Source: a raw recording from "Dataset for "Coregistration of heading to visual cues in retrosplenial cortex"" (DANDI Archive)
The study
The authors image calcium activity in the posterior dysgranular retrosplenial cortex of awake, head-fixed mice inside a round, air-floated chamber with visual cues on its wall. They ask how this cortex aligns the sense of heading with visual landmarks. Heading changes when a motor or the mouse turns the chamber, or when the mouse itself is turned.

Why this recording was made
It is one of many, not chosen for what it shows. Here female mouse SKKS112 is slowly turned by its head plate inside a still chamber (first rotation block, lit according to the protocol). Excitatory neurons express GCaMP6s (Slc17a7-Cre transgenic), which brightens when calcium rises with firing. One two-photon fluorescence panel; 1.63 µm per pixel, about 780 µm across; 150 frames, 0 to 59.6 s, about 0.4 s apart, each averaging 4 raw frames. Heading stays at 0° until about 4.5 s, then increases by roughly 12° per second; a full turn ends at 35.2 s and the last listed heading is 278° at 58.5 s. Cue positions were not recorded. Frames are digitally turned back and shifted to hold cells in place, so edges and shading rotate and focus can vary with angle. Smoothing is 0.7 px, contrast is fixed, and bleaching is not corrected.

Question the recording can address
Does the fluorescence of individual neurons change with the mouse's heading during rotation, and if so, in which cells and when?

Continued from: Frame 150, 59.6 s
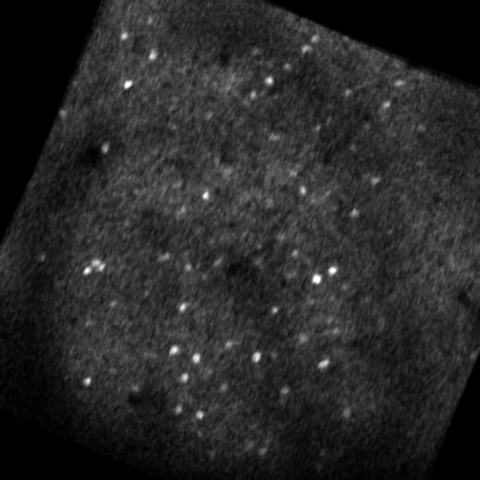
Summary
Excitatory neurons of the posterior dysgranular retrosplenial cortex are seen here through a plane that moves during rotation. Spikes open calcium channels, GCaMP6s brightens, and the signal fades over seconds as calcium is cleared. From other work, this cortex combines visual landmarks with head-direction signals, and its cells also follow the speed of passive turns through vestibular input (PMC8823706).

At fixed heading (0–4.5 s) the tissue was steady, and one soma brightened about 1.5-fold. Once turning began, the set of visible cells changed quickly: 39% of bright somata were still visible 10 s later, against 75% in the same mouse when only the chamber turned. The vessel and neuropil pattern, which depends little on spiking, drifted along with the cells, so most of the turnover is probably axial movement of the tissue. The plane was farthest from its start around 24–28 s, when many somata dimmed and thin processes appeared, then moved back: cells seen at about 12, 15 and 20 s reappeared at about 44, 43 and 36 s, in reverse order. Against this, a few isolated changes look like firing. The best is a soma that rises within about 0.8 s at 29.2–29.6 s and is gone by 31.6 s while its surroundings hold steady. Heading, visual scene, vestibular drive and arousal were not separated.

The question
Individual neurons change fluorescence during rotation, but these frames do not show that the changes follow heading. Frames at the same heading one turn apart share few bright cells (mean correlation 0.21, against 0.67 at the same delay in the chamber-turn recording). The 29.6 s and 59.6 s frames, at about 295° and an extrapolated 290°, are nearly unrelated (0.06), whereas the 44.8 s and 59.6 s frames, nearly opposite in heading, share many somata (0.54). Cells did not come on at matching headings on the two turns more often than at mismatched ones. The plane does not repeat with angle either, so it is not simply locked to rotation. Plane and heading briefly coincide near 85–105° (about 12–14 s and 43–44 s), and many somata match there, but that overlap cannot separate the two. This is not evidence against tuning, because a tuned cell outside the plane is invisible.

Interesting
1. Two touching somata rise and fall together through the whole recording (correlation 0.97), while a third, within about 20 µm, does not join them (about 0.25) although all three are bright at 59.6 s. The pair might share input, but sharing a depth or overlapping optically is the simpler explanation. Confidence that they are coupled neurons is low. Record the pair in a volume, at still tissue, and compare their activity trial by trial.

2. One mid-field soma stays very bright from about 42 s to the end, through more than 200° of heading. It was also bright near 9–14 s and dark around 17–35 s, when the plane was elsewhere. I am confident that it is not narrowly tuned to heading. It could follow turning speed, which was constant, or arousal, or simply hold much indicator or calcium. Add a calcium-insensitive red marker, track pupil size, and record a stationary baseline in its plane.

3. The sliding plane samples the same neurons twice in opposite order, which makes depth measurable. Bright cells also look slightly stretched along the scan lines in nearly every frame, so aligned, elongated profiles, as at 29.6 s, are mostly image blur rather than dendrites. Confidence is high for the blur, moderate for the axial path. A z-stack of this tissue would give each frame a depth, after which firing could be compared between turns for cells in the plane both times.

